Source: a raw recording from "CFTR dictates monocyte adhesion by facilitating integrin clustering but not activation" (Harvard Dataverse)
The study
The authors ask how CFTR, the chloride channel mutated in cystic fibrosis, affects monocyte adhesion and the integrins involved. This part of the archive holds flow-chamber recordings from three experiment days, with or without the chemokine CCL2 and with 0, 10 or 50 uM CFTR inhibitor, collected to compare cell behaviour between conditions.

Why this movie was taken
It is one field of the condition with CCL2 and no inhibitor (2022-09-14). Monocytes (source not recorded for this assay; human blood monocytes elsewhere in the study) are in a chamber that the paper describes as coated with P-selectin and ICAM-1. Greyscale is transmitted light with DIC-like relief; nothing is fluorescently labelled, so integrins cannot be seen. Dark bands at top and bottom appear to be channel walls. Flow runs right to left (inferred from motion); shear stress and time since perfusion began are unknown. No addition during the movie is recorded. 200 frames, 0.3 s apart, 0 to 59.7 s (every third raw frame); no printed clock; 512 x 512 px, about 0.97 um per pixel (inferred). No registration or shading correction. 'Rolling' names the assay, not each cell's behaviour. Cell density differs between fields.

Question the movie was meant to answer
How do monocytes move along, or attach to, the coated surface under flow with CCL2 and no CFTR inhibitor?

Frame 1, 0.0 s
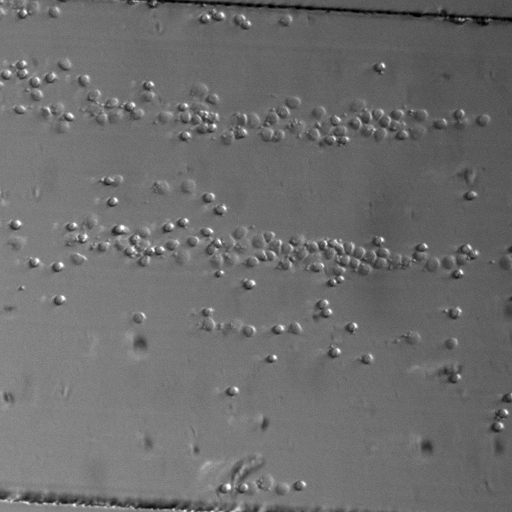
These monocytes are being asked to stop on an artificial vessel wall. In other work, P-selectin catches PSGL-1 on a monocyte's microvilli through fast, short-lived bonds, so the cell tethers and rolls under flow. CCL2 signals through CCR2 and switches β2 integrins (LFA-1, Mac-1) to conformations that hold ICAM-1, turning rolling into arrest, after which the cell can spread. The study asks whether CFTR affects this step; here CFTR is uninhibited, so this field shows baseline behaviour with chemokine. Integrin state must be inferred from how the cells move.

The surface already holds many monocytes, so capture began before the recording. Some cells remain round with strong relief, as expected of rolling, newly captured or arrested but unspread cells. Others are broader and low in relief, which suggests they have flattened and are probably firmly attached. Most lie in two crowded bands running roughly along the flow axis, with scattered cells between. The bands might reflect uneven coating, the path of incoming cells, or attached monocytes helping catch others. Several cells carry small granules, often on the downstream side, possibly platelets or cell fragments. One frame cannot separate rolling from arrest; displacement over the next seconds will.

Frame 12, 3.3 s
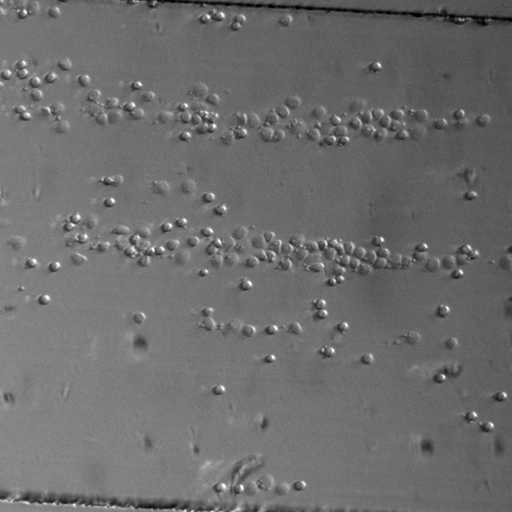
The monocytes now separate into two states. Flattened cells hold position, as do some round ones, probably through ICAM-1-bound β2 integrin, while many other round cells creep downstream. Several outside the crowded bands cover about 5-15 µm in 3.3 s (roughly 2-4 µm/s), far slower than free cells would normally travel, so short-lived P-selectin bonds probably brake them. Granules shift around the edges of some moving cells, suggesting that these cells turn over rather than slide.

Rolling is also uneven. In the adjacent pair at the upstream edge, one cell creeps until 1.2 s, skips about 20 µm by 1.8 s, then creeps again, while its neighbour keeps a steady pace. Probably its last load-bearing bonds broke and new ones caught it. A round cell lying on a flattened monocyte in the lower band rolls off it in steps, about 40 µm by 2.4 s, exposing the flat cell, which stays put. The roller then stops against another round monocyte, where the neighbour, selectin bonds or integrins could hold it. So CCL2 has not arrested every captured monocyte.

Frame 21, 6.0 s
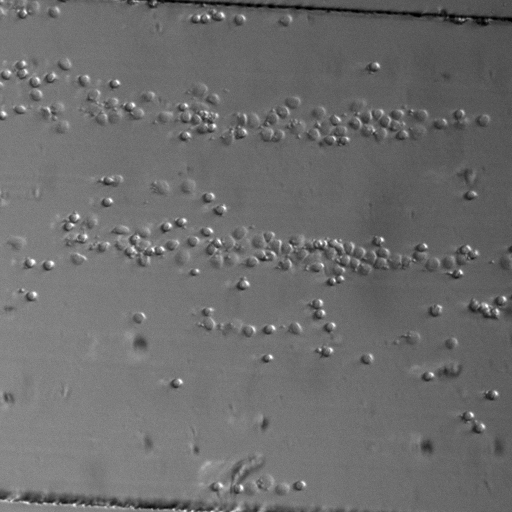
A clump of about four or five monocytes is being slowed by the surface as it enters from upstream. It appears at the edge by about 4.8 s. Its front advances at roughly 50 µm/s from 5.1 to 5.4 s, then nearer 15-20 µm/s by 6.0 s, as the clump loosens into a staggered string. Probably its members grip the P-selectin unevenly, so drag pulls them apart. What joined them is not visible, though PSGL-1 bound to L-selectin or to platelets could do it.

A lone round cell near the lower wall does the opposite. It creeps at about 5 µm/s until 4.8 s, then covers some 30 µm in the next 1.2 s, probably because fewer bonds now share the load. Many other round cells move only 2-12 µm, and the flattened cells hold position. No roller clearly converts to spread adhesion here, so bond turnover still seems to govern these rollers despite CCL2.

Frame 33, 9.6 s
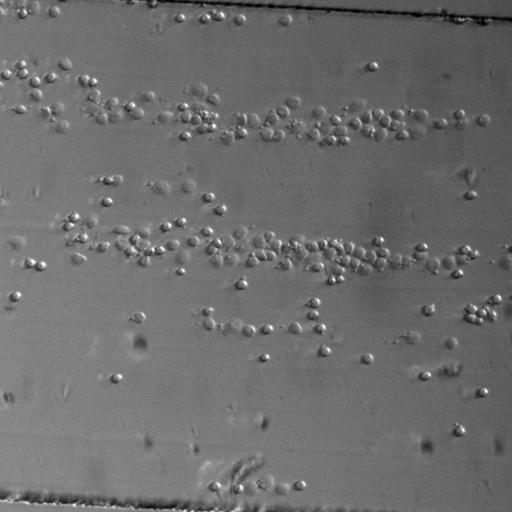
The clump of monocytes has nearly come to rest, suggesting that surface bonds now share the drag on it. Its front moves about 4 µm by 6.6 s, then only a few more by 9.6 s, while its members gather into a tight group of roughly six or seven. The loosening I attributed to drag was therefore temporary: trailing cells probably kept coming until leading cells held them up. Whether integrins or many P-selectin bonds hold the group cannot be told.

The accelerating cell near the lower wall covers another 22 µm or so by 6.6 s, then slows to about 10 µm/s without arresting, probably because new bonds formed. In the pair farther upstream, one monocyte detaches at about 8.7 s, leaving a faint blur as the flow takes it. Its partner, until then creeping at about 3 µm/s, skips some 11 µm by 9.3 s and slows again, keeping the granules that had lain between them. Perhaps the two had been supporting or shielding each other, or were linked through those granules. Flattened cells still hold position, so firm adhesion and reversible tethering coexist.

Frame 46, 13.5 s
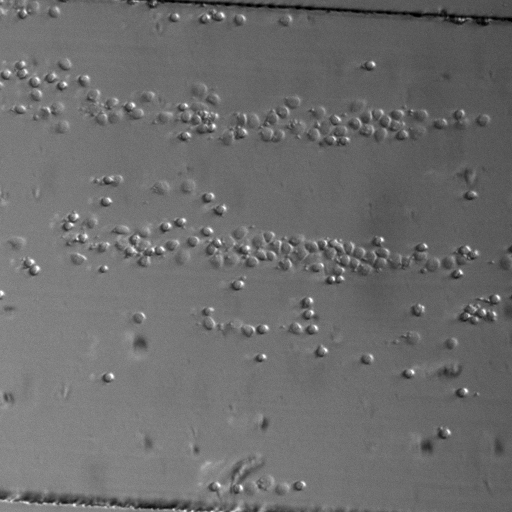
The lower band of attached monocytes is itself serving as a rolling surface. One round cell passes over flattened neighbours, covering roughly 45 µm downstream, mostly after 10.2 s, at about 12-15 µm/s, while those beneath hold position. PSGL-1 on attached cells could offer brief grip to L-selectin on the roller, which would favour the cell-assisted capture I suggested for the bands. The selectins are unseen, and drag along a bumpy cell layer could look similar.

On open coating, other round cells still roll at about 1-5 µm/s, mostly without large jumps. One small cell below the band seems to skip some 70 µm by 12.3 s and then creeps, as if it lost its bonds and was recaptured, although replacement by a similar cell is possible.

The clump's front creeps only about 3 µm and one isolated round monocyte upstream barely moves, so stopping does not require visible flattening. Either integrin arrest or many selectin bonds could explain that.

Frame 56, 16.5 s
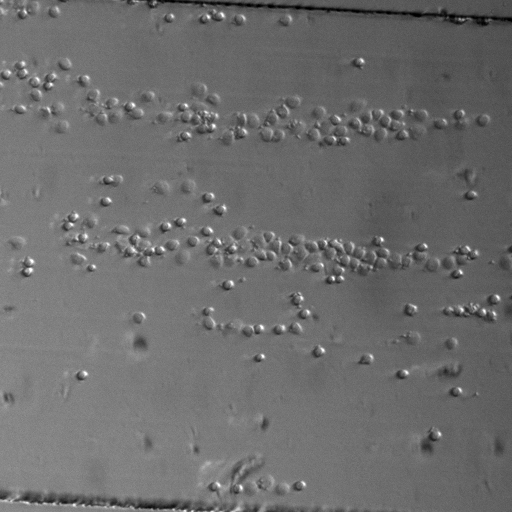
An attached monocyte on the open coating is now a brief stepping stone for a roller. The round cell creeps up against it at about 3 µm/s until 15.0 s, then passes over it within about 0.9 s at some 20 µm/s and slows again on its downstream side. The lower cell does not move. This fits weakened substrate contact during the crossing, then new P-selectin bonds. Raised position in faster flow could explain the acceleration, so contact with another cell need not strengthen grip.

The clump stretches into a file: its leading cells advance about 15-17 µm, mostly after 14.4 s, while its rear cells stay nearly in place. Its earlier near-stop was therefore not stable arrest of the whole group; the rear members probably carry stronger bonds.

A roller toward the lower wall speeds up from roughly 3 to 15 µm/s after 15.0 s, again suggesting bond loss. Flattened monocytes still hold, and no roller visibly spreads.

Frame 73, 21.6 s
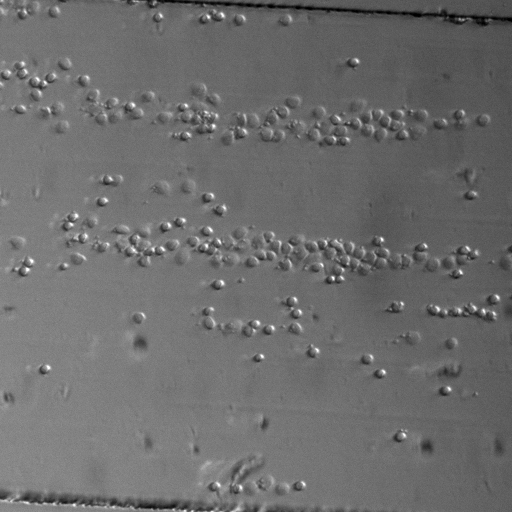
The same coating and chemokine still hold some round monocytes while others roll past, so neighbouring cells differ in bond strength. Two round monocytes below the lower band keep their positions within about 1 µm, although small granules at their edges shift. These could be arrested by integrins without having spread, but dense selectin bonds are not excluded. Nearby rollers advance at about 1-7 µm/s, and granules swing around several, consistent with turning.

Two rollers lose grip late, probably because too few bonds resisted drag: the one nearest the lower wall rolls at about 2-6 µm/s, covers some 14 µm from 20.1 to 21.0 s, then slows; another, farther downstream, goes from about 5 µm/s to a 14 µm jump after 20.7 s.

The clump's stretched file may itself capture. A round cell absent from it at 18.6 s appears on top by 19.2 s, passes over the leading cells and is the new front by 19.8 s, while those beneath hardly move. Attached cells probably caught it from the flow, as PSGL-1-L-selectin contacts would allow, although its arrival is not seen. Elsewhere, one roller catches its downstream neighbour by about 19 s and slows; that neighbour then edges sideways around an attached cell. No roller visibly spreads.

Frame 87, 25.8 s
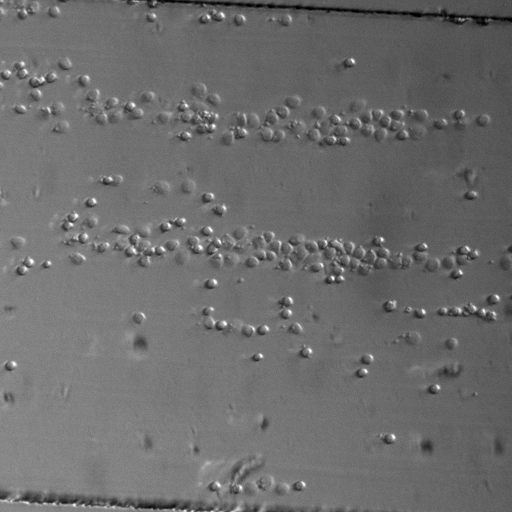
The coating holds one monocyte while its neighbour rolls by, which argues that grip differs between cells rather than only between coating patches. Below the lower band, a roller comes level with a stationary round cell and draws past it by 25.8 s, speeding from about 3 to 6 µm/s.

Another roller pauses against attached cells until 23.1 s, crosses a flattened monocyte at about 13 µm/s, then slows sharply beyond it. This repeats the stepping-stone sequence and again fits weak grip on top of a cell, then fresh substrate bonds. The farthest-downstream roller toward the lower wall stutters: about 16 µm in 1.5 s, almost none until 24.3 s, then another 17 µm, probably bond rupture and reformation without lasting integrin arrest.

A granule breaks from the clump's front cell by about 23.1 s and creeps ahead at some 3 µm/s, so it probably binds the surface itself, as a platelet or PSGL-1-bearing fragment might. No roller visibly spreads.

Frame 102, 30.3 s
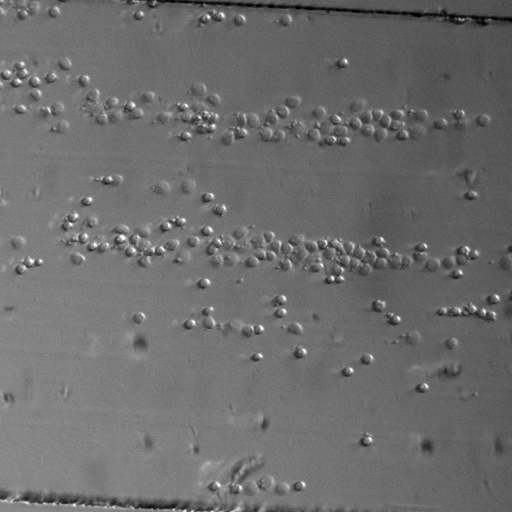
The newest member of the clump's file breaks away, so passing over attached cells had slowed it without holding it. This front monocyte dashes about 10 µm by 26.4 s, reaches the granule it shed, and creeps on with it, covering roughly 25 µm in all. The file behind stays within about 1 µm, so its cells grip more strongly than the leader did. Whether cell and granule have actually rejoined is unclear.

Capture among rollers is just as brief. A round cell appears just upstream of a rolling pair at 26.4 s, squeezes between the two by about 27.0 s, emerges downstream still touching one, and is gone by 28.8 s, probably back in the flow. Lower down, a roller passes an attached monocyte, moving about 20 µm by 27.3 s (around 13 µm/s), then slows to 3-4 µm/s, again fitting lost then renewed P-selectin bonds.

The roller nearest the lower wall creeps at about 2-3 µm/s until 29.4 s, then jumps some 12 µm in 0.9 s, while its granule swings from the downstream edge to its flank. That is probably bond rupture with rotation, including some twist off the rolling axis. Flattened cells hold, and no roller visibly spreads.

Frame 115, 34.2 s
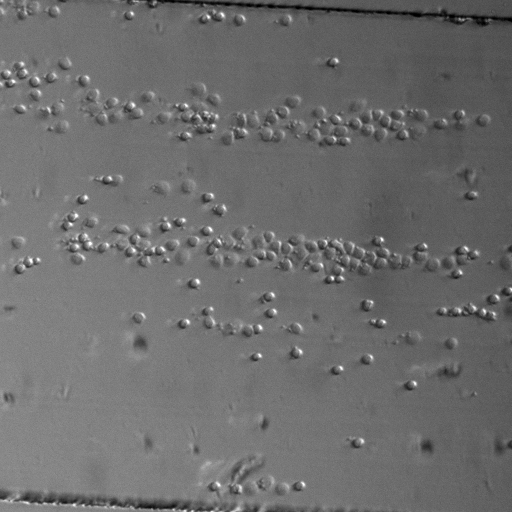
Rolling on the open coating has settled into steady bond turnover. Rollers scattered across the field, including the one nearest the lower wall that jumped in the last interval, mostly advance about 8-11 µm in 3.9 s, or 2-3 µm/s, with no large skip; a few cover only 4-6 µm. Such similar speeds suggest that P-selectin bonds form about as fast as drag breaks them. Two round monocytes among them move no more than about 1 µm, so immobile and rolling cells still share the surface.

The clump's former leader travels about 14 µm with its granule still close, now directly downstream of it, which makes reattachment more likely, although matched speeds could look alike. The file behind still holds. On the roller nearest the lower wall, the granule moves from flank to downstream side, again implying off-axis twist, perhaps from uneven bonds.

At the downstream end of the lower band, a round cell rolls off a flattened one and covers about 30 µm in steps, the largest some 14 µm near 32 s, then stalls against other round monocytes. Its bonds with attached cells or coating probably broke and re-formed on the way. No roller visibly spreads.

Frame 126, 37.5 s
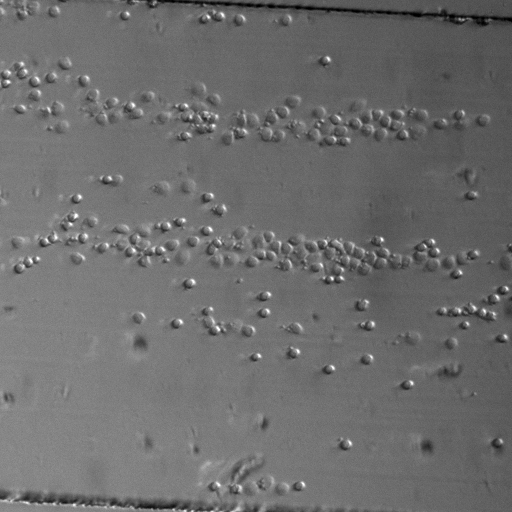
New monocytes are still being recruited, showing that the P-selectin coating continues to support capture. Three round cells join the open coating. One rolls in from upstream toward the lower wall at about 3 µm/s, and another enters faster, near 9 µm/s. The third, a small cell, is first a blur just upstream of the clump's stationary rear at 34.5 s, brakes beside it by 34.8 s, speeds up to over 10 µm/s, then slows to about 5 µm/s. It was probably caught from the flow, perhaps helped by contact with the clump.

Farther downstream, a roller creeps onto one attached monocyte until about 36.0 s, then crosses the next at roughly 20 µm/s, repeating the stepping-stone pattern. In the upstream lower band, moving cells instead pile up behind a stationary round cell, so attached cells can also obstruct.

The clump's former leader is braking: it covers about 9 µm by 36.3 s, then scarcely 1 µm to 37.5 s, still round, with its granule pressed against its downstream side. More selectin bonds or newly engaged integrin could do this. The file and flattened cells hold, and no roller visibly spreads.

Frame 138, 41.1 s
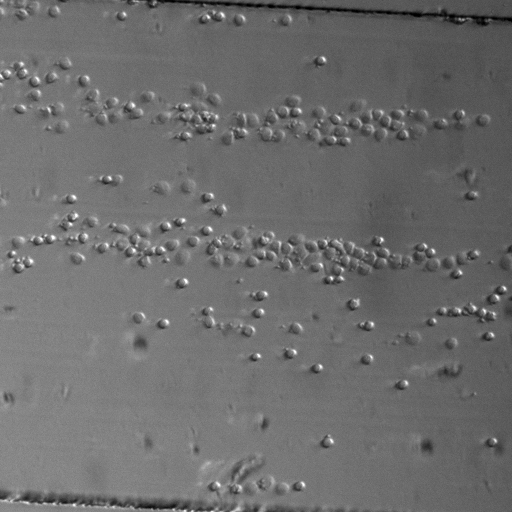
A roller on the open coating has converted to a sustained stop. The clump's former leader moves less than 1 µm from 37.5 to 41.1 s, after rolling for some 20 s, and stays round. Integrin arrest fits, but many selectin bonds or its attached granule could also hold it.

Attached monocytes may also be catching a roller rather than just letting it pass. A round cell crosses the lower band at about 30 µm/s from 38.7 to 40.5 s, then almost stops on a flattened neighbour by 41.1 s. It may have come from the small group farther upstream, which lost a cell, but crowding prevents certain tracking. This stop favours PSGL-1–L-selectin grip between cells, although the bumpy layer could simply block it.

Bond loss can also end capture. Below the band, a round monocyte creeps about 9 µm past attached cells until 38.7 s, then vanishes as a streak runs downstream at 39.0 s, so the flow probably swept it away.

The downstream roller nearest the lower wall jumps roughly 12 µm from 38.1 to 39.3 s, then slows to about 2 µm/s. Its granule swings from the downstream to the upstream side, consistent with rotation as bonds broke and re-formed. The clump's file and flattened cells hold; no roller visibly spreads.

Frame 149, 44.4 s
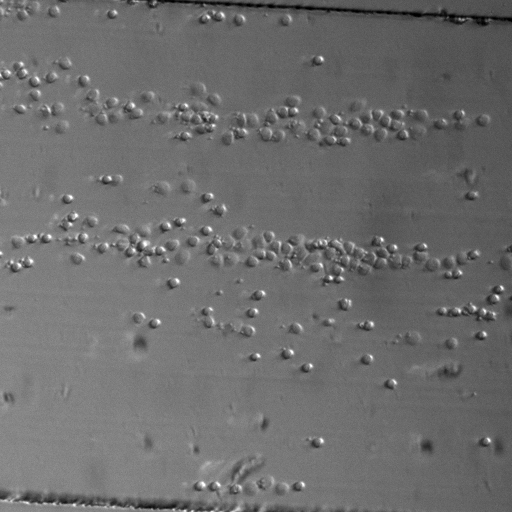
Catching on an attached cell proves brief: the roller that almost stopped on a flattened monocyte in the lower band has left it by 42.3 s, about 35 µm downstream at nearly 30 µm/s. It pauses among the next attached cells until 43.2 s, then dashes another 50 µm or so by 43.8 s. My suggestion that its neighbour had caught it therefore weakens; a short-lived selectin bond or a physical bump would both fit. Farther upstream, another round cell crosses the band's attached cells at about 20 µm/s until 42.6 s, then creeps against the next ones.

The small late arrival on the open coating probably lost all its bonds. It creeps until 42.6 s, then seems to reappear some 65 µm on at 42.9 s, touching the downstream side of the stopped former leader, pauses there until about 43.5 s, and moves off at about 15-20 µm/s. That stopped cell may thus have helped recapture it, though only incompletely. A different cell arriving there is possible.

Other rollers hold about 2-4 µm/s, while several round neighbours, the former leader among them, stay put. The clump's file and flattened cells hold, and no roller visibly spreads.

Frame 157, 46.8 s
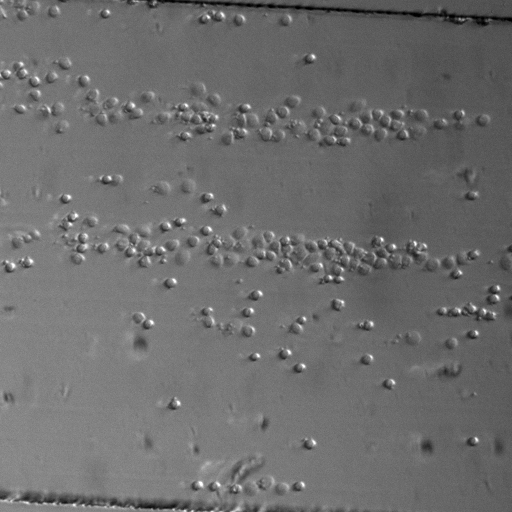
The lower band of attached monocytes is now intercepting a second clump. It enters from upstream by about 45.6 s, pauses briefly, then races over the attached cells at roughly 60-80 µm/s before gathering against a round monocyte by 46.8 s. Its speed suggests few load-bearing bonds; the halt could be a selectin-PSGL-1 catch or simple obstruction, and whether it lasts is not yet clear.

The open coating also captures directly: a round, granule-bearing cell appears toward the lower wall by 45.3 s, with no attached monocyte nearby, then creeps at about 4 µm/s. Probably P-selectin caught it from the flow, so capture does not require a cellular foothold.

The small, probably recaptured cell slows further to about 10 µm/s and reaches an attached monocyte. In the upper band a round cell apparently crosses its neighbours, covering some 45 µm, so rolling over cells is not confined to the lower band.

The first clump's file and most flattened cells hold; no roller visibly spreads.

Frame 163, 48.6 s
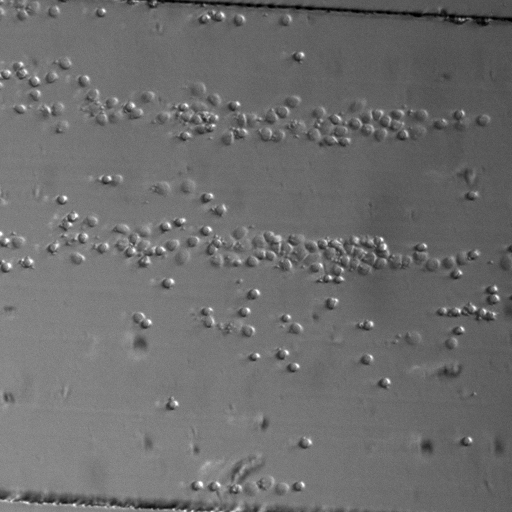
The second clump's halt in the lower band was temporary, so its members were held by reversible contacts. They string out until 48.0 s, reaching the next round monocyte ahead, then the group dashes about 40 µm over attached cells by 48.6 s (roughly 70 µm/s). The round monocyte where they first gathered stays behind in its old place. One member now lags beside the second round monocyte, suggesting that it gripped better than its companions and that its links to them gave way. Selectin-PSGL-1 bonds that ruptured under the group's drag would fit, as would a physical bump the cells finally cleared.

The small, probably recaptured cell passes an attached monocyte at a steady 8 µm/s or so, so this neighbour neither catches nor launches it. Near the first clump's file, another roller slows from about 15 to 4 µm/s after 47.4 s as it draws alongside a stationary round cell, probably by renewing surface bonds. The cell captured on open coating slows to about 1 µm/s, so its grip has strengthened since it landed. The file and flattened cells hold; no roller visibly spreads.

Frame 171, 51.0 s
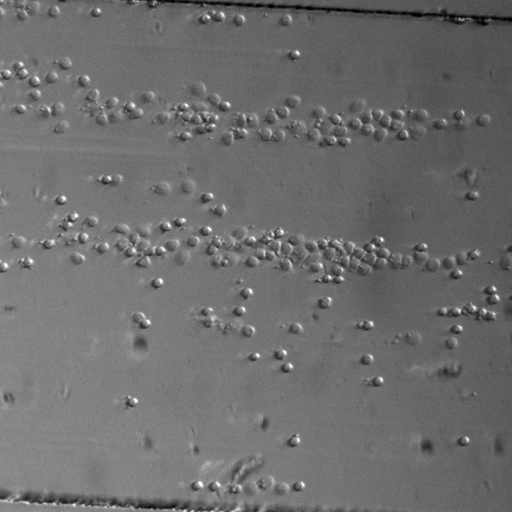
The open coating briefly loses and then regains a monocyte, with no neighbour near enough to help. The granule-bearing roller captured there earlier creeps at about 2 µm/s until 50.1 s, skips roughly 35 µm by 50.7 s, then almost stops. Probably its last load-bearing P-selectin bonds failed and new ones formed at once. Such abrupt braking need not mean integrin arrest, and this cell has only just stopped.

The small, probably recaptured cell loses its grip at the same time. It pauses beyond the attached monocyte from 49.5 to 50.1 s, then dashes over a patch of granules and is on the attached cells downstream by 51.0 s, some 60 µm on. It has not detached from the surface layer altogether; contacts with attached cells and granules may keep it there.

The second clump moves on along the lower band, fast at first, then at roughly 25-30 µm/s, covering some 90 µm and stringing out, while at least one cell stays behind. Attached monocytes are therefore slowing this group without holding it. Other rollers keep to about 2-5 µm/s. The first clump's file and flattened cells hold, and no roller visibly spreads.

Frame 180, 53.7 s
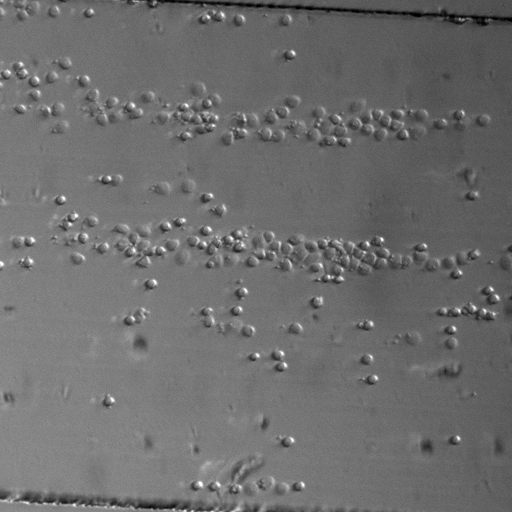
Bonds on the open coating still break before they can become lasting arrest. The granule-bearing monocyte that had almost stopped creeps until 52.2 s, skips about 15 µm by 52.8 s and slows again, so its halt was probably selectin braking rather than integrin arrest.

The small, probably recaptured cell leaves the attached pair by 51.3 s and slows within 0.3 s, about 30 µm past the granule patch. It emerges with a granule it did not carry before, so it probably picked one up on the way, and part of the patch is gone. It creeps from about 52 s, then moves up to an attached monocyte by 53.4 s. That monocyte had just been passed by another roller, which paused beside it and then slipped past after 52.2 s, so it obstructs rollers without holding them.

The second clump brakes in the lower band, covering roughly 20 µm by 51.6 s and then moving at about 5-10 µm/s. Attached cells now slow it more strongly, by selectin-PSGL-1 grip or crowding. The first clump's file and flattened cells hold; no roller visibly spreads.

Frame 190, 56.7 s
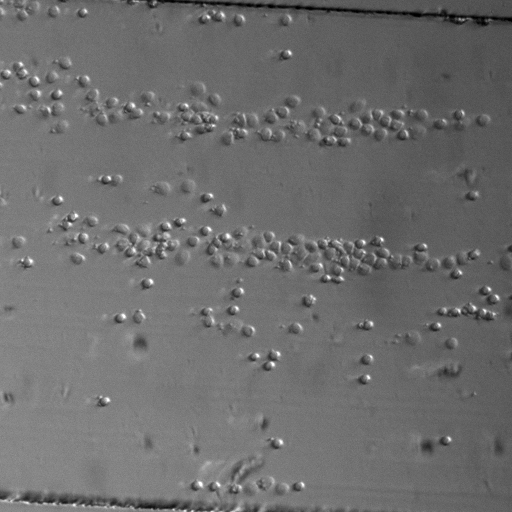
The lower band's hold on the second clump proves reversible again. The clump creeps at about 4-5 µm/s until 56.1 s, then dashes some 40-45 µm by 56.7 s (roughly 70 µm/s) and bunches among attached cells downstream. Stop and dash fits drag on a whole group overcoming a few shared selectin-PSGL-1 bonds, or the group clearing a physical bump. The stronger braking I noted was thus another pause.

Near the downstream edge, a round monocyte beside a flattened one is gone between 56.1 and 56.7 s, having rolled out quickly or detached; the flattened cell stays, consistent with integrin-supported adhesion.

On open coating, neighbours still differ in grip: in one pair, one cell rolls at about 4 µm/s past its partner, which moves near 1 µm/s, while the small cell ahead holds. A granule-bearing roller closer to the lower wall speeds from about 1-2 to 8 µm/s after 56.1 s, probably losing bonds. The first clump's file holds; no roller visibly spreads.

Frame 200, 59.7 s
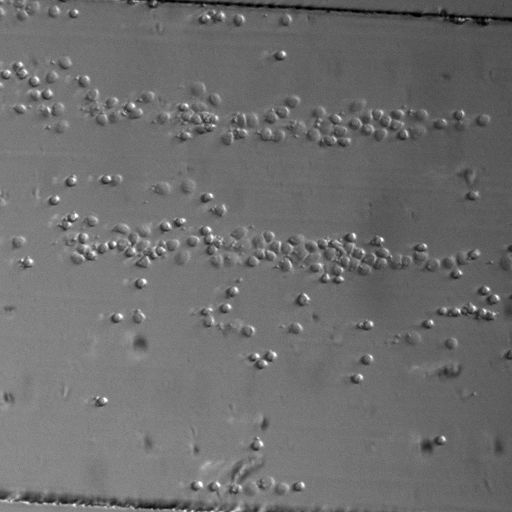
The lower band again lets the second clump go piecemeal. The clump advances at about 15 µm/s until 58.2 s and nearly stalls; then its leading cells string out downstream by 59.7 s, some 75 µm from where its front began, while the attached cells beneath stay put. Repeated stops fit a few reversible selectin-PSGL-1 bonds, or bumps.

On open coating, a round cell appears at 58.2 s just past an attached pair and slows to a few µm/s. The pair is intact, so this cell was probably newly captured from the flow. The granule-bearing roller near the lower wall jumps about 9 µm from 57.6 to 58.2 s, then slows to about 4 µm/s as its granule swings from downstream to flank: bond rupture, rotation and regrip. The other granule-bearing monocyte, which skipped twice earlier, has instead slowed to under 0.5 µm/s since about 58 s; whether that lasts is unknown.

The first clump's file and its former leader hold. Across the minute, no roller visibly spread. With CCL2 and uninhibited CFTR, stable adhesion, selectin-like rolling and an occasional rolling-to-stopping conversion coexist; the flattened cells probably activated their integrins before recording began. CFTR's contribution needs the inhibitor fields.

